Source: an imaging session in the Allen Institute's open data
# A thin band of visual cortex answers fast motion while the cells around it go quiet

When stripes raced across the screen in front of this resting mouse, its primary visual cortex became quieter. Averaged over directions of motion, nearly half of 2,906 neurons fell below their activity on a blank screen, and only one in ten rose. The exceptions gathered at one depth. About 250 µm below the surface, 28% of neurons were excited, roughly three times the share found 40 µm higher or lower. Sixty cells from that depth were enough to tell the direction of the fastest motion almost without error.

The same tissue did a second striking thing. While the mouse sat still, steadily drifting stripes often set neurons at every depth pulsing together, four to six times a second. Up to a point, stronger or faster stripes quickened the pulse. It vanished when the mouse ran.

## The circuit and the experiment

Primary visual cortex receives signals from the eye through the thalamus. Thalamic fibres end most densely in layer 4 and the lower part of layer 3. Activity passes from there to the rest of layers 2 and 3, which send it on to other cortical areas. Layer 1, at the surface, holds a sparse set of inhibitory neurons. At each stage, local inhibition and the animal's arousal help decide which cells fire.

This 19-week-old male mouse made the fast calcium indicator jGCaMP8s in excitatory and inhibitory neurons alike, so the two cannot be told apart here. The indicator was tethered to ribosomes, which concentrates it in cell bodies. Eight planes, each 400 µm square, were imaged between 47 and 333 µm deep. The top plane was sparse, with 68 cells, and lay mostly in layer 1. The deepest planes probably reached layer 4, and the last, with larger cell bodies, possibly layer 5, although layers are judged only from depth and appearance. Activity is given as ΔF/F, the percentage by which a cell's fluorescence exceeds its baseline.

The mouse had no task. For about an hour it watched 1,093 drifting gratings in eight directions, each lasting two seconds and followed by one second of grey. One series varied contrast from 5% to 80% at a drift rate of 1 Hz. The other varied drift rate from 1 to 15 Hz at 80% contrast. Both were repeated after six minutes of grey screen. "Fast" below means 8 or 15 Hz, which is 200 or 375 degrees per second. The mouse ran for only about 5% of the time, so this is mainly a portrait of resting cortex.

The familiar properties were present. At high contrast, 91% of neurons distinguished among the directions. The population identified direction on 89% of held-out trials at 5% contrast, and on at least 99% at every higher contrast. Guessing would give 12.5%.

## Stronger stimuli leave the population quieter

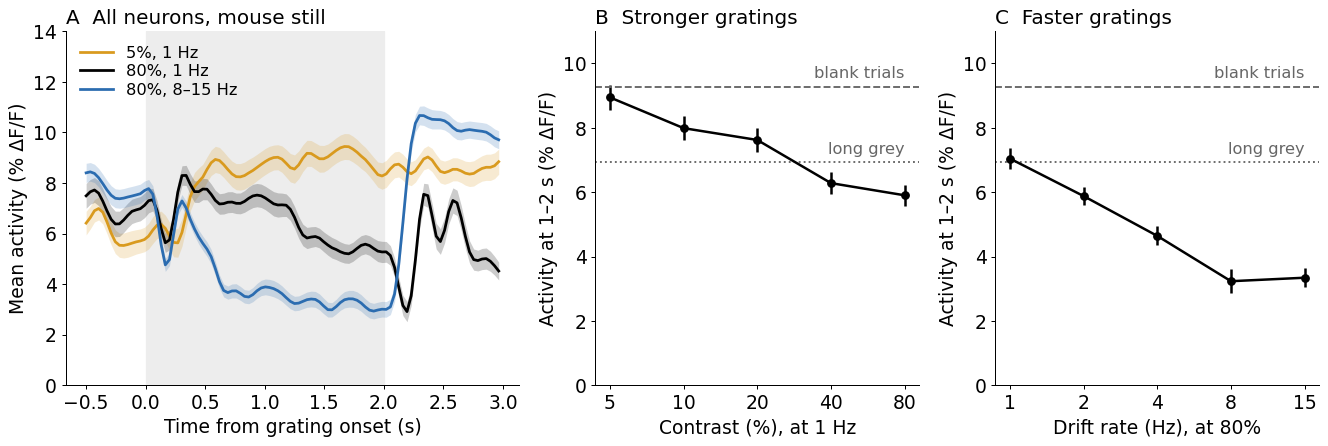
In the still mouse, mean activity during the last second of a grating fell as the grating grew stronger. It was 8.9% ΔF/F at the lowest contrast and 5.9% at the highest, although that same grating gave 7.0% in the drift-rate series. Fast gratings brought it down to 3.3%. By comparison, it was 9.3% on occasional blank trials and 6.9% during the long grey period. Slow gratings therefore lowered activity only modestly, and not against every baseline. Fast gratings cut it by half or more against either.

Averaged over directions, fast gratings suppressed 48% of neurons and excited 10%, relative to blank trials. Relative to the long grey period the figures were 59% and 18%. Raising contrast from 5% to 80% lowered the activity of 47% of neurons and raised that of 9%. The layer 1 plane was the most lopsided, with 66% lowered and 3% raised. These averages hide selective excitation: 35% of neurons were driven by a slow, strong grating moving in their own best direction.

Suppression came quickly. Activity began to fall within about 100 ms and reached a first trough near 190 ms. When a fast grating ended, 77% of neurons became more active, and the population recovered in about a quarter of a second. It rose only a little above the blank level, so this response to the grating's end looks mostly like release from suppression. The fall belonged to the cells themselves: in uncorrected fluorescence it was four times larger in suppressed cell bodies than in the tissue around them.

Its depth varied greatly, probably with arousal. In the first drift-rate series, during pauses between runs, activity was 2% ΔF/F under fast gratings and 13% in the grey gaps after them. In the second, when the mouse hardly moved, the figures were 4% and 8%.

Earlier work with slow gratings found that high contrast recruits somatostatin-expressing inhibitory neurons and suppresses VIP-expressing ones, and that many layer 2/3 pyramidal cells prefer low contrast (Millman and colleagues, 2020). Inhibition that grows with the stimulus is thus a likely cause, though a loss of background excitation would look the same. That study found outright suppression rare outside VIP cells. Here even slow, strong gratings suppressed 22% of neurons, too many to be confined to that small class. A sensitive indicator may be revealing the loss of ongoing firing that older indicators missed.

## Fast motion excites a narrow band near 250 µm

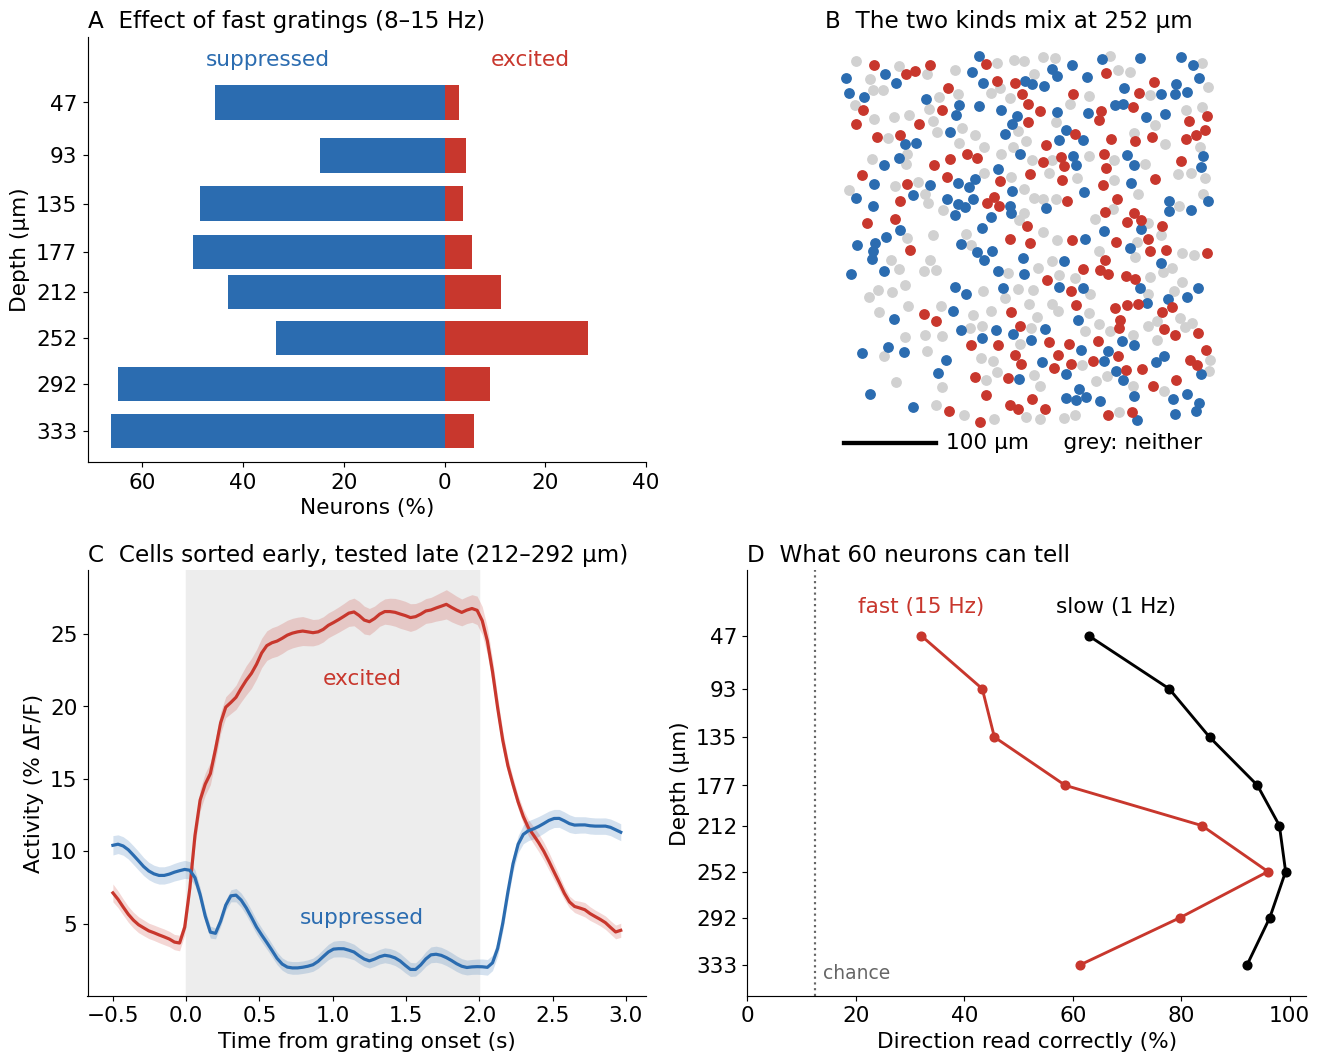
At 252 µm, fast gratings excited 129 of 453 neurons, or 28%. They excited 11% at 212 µm, 9% at 292 µm and 3–6% at every other depth. Just beneath the band, about two thirds of neurons were suppressed. The band is therefore probably less than 80 µm thick. Even within it a third of the cells were suppressed, and they lay side by side with the excited ones. Cells sorted into these two kinds early in the session behaved the same way later.

When each cell was judged at its own best direction, on separate trials, 43% at 252 µm answered fast gratings, against 17% and 14% in the adjacent planes. Some 40% of cells in the band preferred a fast grating to any slower one, compared with 9% at 135 µm and 5% at 333 µm. The excited cells were orientation selective, and their preferences covered all eight directions.

Information about fast motion peaked at the same depth, but fell away more gently. Sixty randomly chosen neurons at 252 µm identified the direction of a 15 Hz grating on 96% of held-out trials. Sixty from either adjacent plane still scored about 80%, whereas sixty at 135 µm managed 46%, and sixty at 333 µm managed 61%. For slow gratings, the cells at 252, 135 and 333 µm scored 99%, 85% and 92%. The band thus did well at both speeds, but only for fast motion was its advantage large.

The band appeared at the same depth in both halves of the session and during running. It survived comparison of equally noisy cells, and it was present before any correction for surrounding fluorescence. Stray light from the screen is an unlikely cause, because neighbouring cells moved in opposite directions. The 135 µm plane, recorded at the same instants, showed no such band.

Responsiveness in mouse visual cortex is known to increase from layer 2 towards layer 4 (O'Herron and colleagues, 2020). The surprise here is the steep decline below the peak. The band lies among small, crowded cell bodies, so it may be the upper part of layer 4 or its border with layer 3. One guess is that its cells receive a distinct, rapid stream of thalamic input. Another is that they are a distinct cell type, better able to follow rapid input that reaches their neighbours too.

## The fast cells are early, quiet at rest and active together

Cells excited by fast motion at 212–292 µm began to respond about 50 ms after a grating appeared, even a slow one. That was some tens of milliseconds before their suppressed neighbours began to fall. The absolute timing is uncertain by about 20 ms, but it would fit direct thalamic drive.

The fast cells also stood apart when there was nothing to see. Among strongly responsive neurons at these depths, the 210 that preferred fast gratings had a median activity of 2.0% ΔF/F during the long grey period. The 450 that preferred slower gratings had 8.3%. The fast cells' sparse spontaneous activity was coordinated. Pairs of them had a mean correlation of 0.11, against 0.06 for mixed pairs and 0.05 for pairs of slow cells. None of a thousand random groupings came close. Shared input or preferential connections could each produce this.

It is tempting to think that the early cells silence the others by recruiting inhibition. One result argues against the simplest version of that idea. On trials when the excited cells responded more than usual, the suppressed cells were also slightly more active, with a correlation of 0.25.

A fluctuation common to the whole population may mask any competition. That fluctuation accounted for 12% of trial-to-trial variance and moved 97% of neurons in the same direction. It was broad in space: correlations between pairs declined only from 0.11 at 30–60 µm apart to 0.09 beyond 300 µm.

## Gratings start a rhythm and set its pace

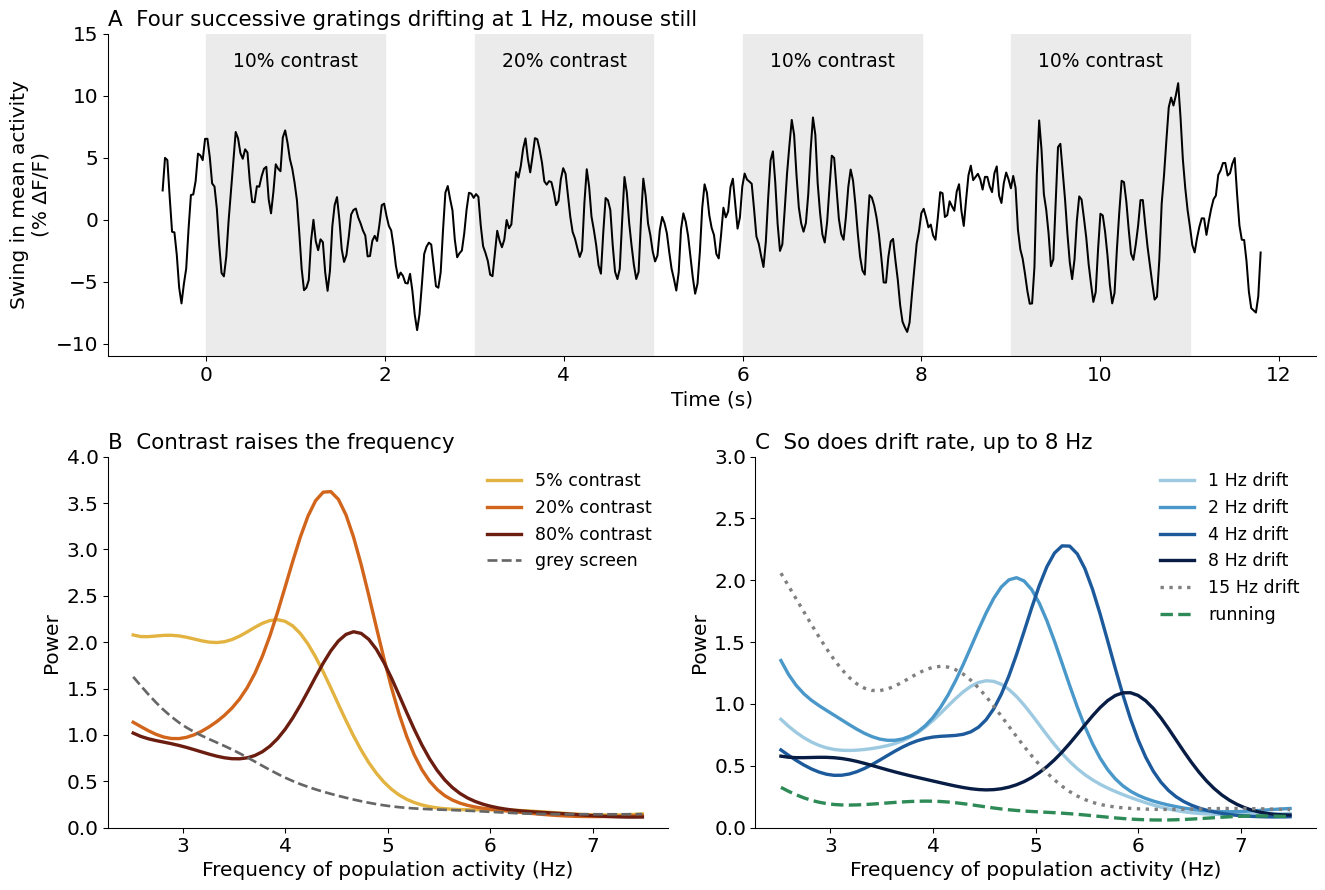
In the still mouse, the population often oscillated visibly during a single grating, as in the especially clear stretch shown above. At contrasts of 10–40%, 56% of 294 trials showed more power at 3.5–6 Hz than all but 5% of stretches of the long grey period. The rhythm was less common at both 5% and 80% contrast. About a third of all gratings reached this level, but only one fast grating in six, much like blank trials. The grey screen produced no comparable peak in the spectrum.

Participation was nearly universal. Pooled over rhythmic trials, 98% of neurons were locked to the oscillation of the other cells, including 93% of those in the layer 1 plane. No group fired in the opposite phase.

The frequency depended on the stimulus. It rose from about 3.9 Hz at 5% contrast to 4.4 Hz at 20% and 4.7 Hz at 80%. Drift rates of 1, 2, 4 and 8 Hz gave rhythms of 4.5, 4.8, 5.3 and 5.9 Hz. Both progressions repeated in each half of the session. The trend broke at 15 Hz, where only a weak peak near 4 Hz remained. The circuit was not simply following the passing stripes, since an eightfold change in drift rate shifted its frequency by less than a third. Each plane was sampled 9.5 times a second, but the planes were scanned in staggered pairs, which allows these frequencies to be resolved.

Breathing or brain movement could also make an image pulse. Movement, however, should brighten some cells while dimming others. Moreover, a tuned cell's oscillation was 3.7 times larger during its preferred direction than during its worst, although the cell was only about 1.2 times brighter. The rhythm appears to chop each neuron's own visual response into packets.

It went with modestly weaker responses. For the same stimulus, responses to the preferred direction were 19% smaller on rhythmic trials. The population still reported direction on 98–100% of those trials.

Electrical recordings have described a 3–6 Hz rhythm in the visual cortex of immobile mice, proposed as a relative of the primate alpha rhythm (Senzai and colleagues, 2019). Visual stimuli can evoke it, and it reduces responsiveness (Einstein and colleagues, 2017). It has been tied to the loop between thalamus and cortex (Nestvogel and McCormick, 2022). This is probably the same rhythm. If each cycle consists of a burst followed by a period of inhibition, stronger input might end the pause sooner and so raise the frequency. That explanation is a guess.

## Running stops the rhythm and favours the deeper cells

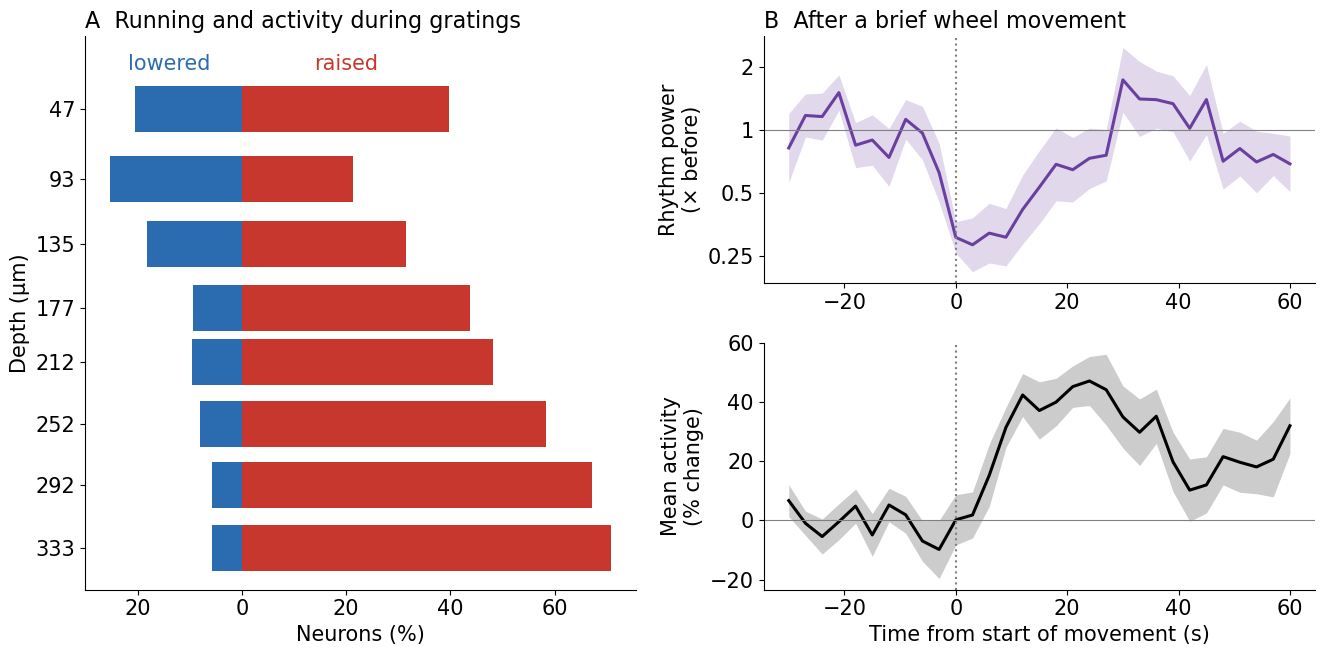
Most running fell within one 14-minute series, which supplied 61 running and 159 still grating trials. None of the running trials was rhythmic, against 23% of the still ones. For matched stimuli, running nearly doubled mean activity, from 4.9% to 9.3% ΔF/F. Responses to each cell's favourite gratings grew about 1.7-fold. Activity in the grey gaps fell by about a sixth, so running did not simply brighten the tissue.

The effect on individual cells changed steadily with depth. At 93 µm, running raised the activity of 21% of neurons and lowered that of 25%. At 333 µm it raised 71% and lowered 6%. Chance would give about 2.5% in each direction. The layer 1 plane departed from the gradient, with 40% raised and 21% lowered. Cells kept their individual effects between earlier and later runs, with a correlation of 0.83.

Running did not remove the population's bias towards slow motion. Mean activity during running was 15% ΔF/F for 1 Hz gratings and 6–7% for fast ones.

Thalamic neurons are known to respond more strongly in alert animals, especially to rapid stimuli (Reinhold and colleagues, 2023). A thalamus that stops oscillating and relays more input could explain both the lost rhythm and the larger gain in the deep planes. Added inhibition might cancel that gain in upper layer 2. Running and arousal cannot be separated in this session.

## The cortex stays altered for half a minute after a fidget

Twelve times during the gratings, the mouse broke its rest with a clear, brief movement of the wheel, typically for about two seconds. Two changes followed on different schedules. The power of the rhythm dropped at once to 30% of its previous level, stayed there for about ten seconds and had recovered by thirty. Mean activity rose more slowly. Between 15 and 39 seconds after the movement began, it exceeded its earlier level by 37% of the session average.

Each change followed 11 of the 12 movements, and neither was matched when the movement times were shifted. With slighter twitches included, making 22 movements, the rhythm dropped almost as far, but the late rise was only 19%. Nearly half of that was recovery from a lull before the movement. Two moments of equal stillness could thus find the cortex in different states.

The fidget may simply mark a brief arousal, with a release of acetylcholine or noradrenaline that has both rapid and lingering effects. The late rise is the least secure finding. It rests on few events, and slow changes in blood flow can alter fluorescence. After the twelve clear movements, estimated firing rose only about half as much as fluorescence, so part of the effect may be optical.

## Tuning holds steady while the state drifts

Selective responses faded somewhat within a grating, but showed no fatigue from one grating to the next. At the preferred direction, a strong, slow grating gave 37% ΔF/F both early and late in its two seconds. Calcium decays slowly, however, and estimated firing fell by about a quarter between the first second and the last. Repeating a direction on the next trial left the response at 101% of its usual size. A preceding grating at right angles left it at 94%. That is the reverse of what stimulus-specific adaptation predicts, though lingering calcium could explain so small a gap.

The two contrast series began 34 minutes apart and produced the same mean activity, 7.5% ΔF/F. Of 1,293 cells clearly tuned in the first, 81% kept the same preferred orientation in the second, where chance would give 25%. The rhythm was equally common in both. Upper cells did weaken and deeper cells strengthen between the two drift-rate series. The focus also drifted about 9 µm over the hour, and the mouse stopped running, so that shift cannot be credited to adaptation.

The clearest slow change came during the six minutes of grey, which began just as the mouse finished a short run. Population waves at about 1–2 Hz came in bouts and grew more than fourfold in power between the first and last 90 seconds. Mean activity barely changed after the first half minute. The mouse was probably settling and becoming drowsy, though no pupil measurement is available to confirm it.

These results come from one patch of cortex in one largely resting animal. The band's thinness is the observation most in need of repeating. If it holds, two experiments imaging only 40 µm apart could differ threefold in how many neurons they find excited by fast motion.

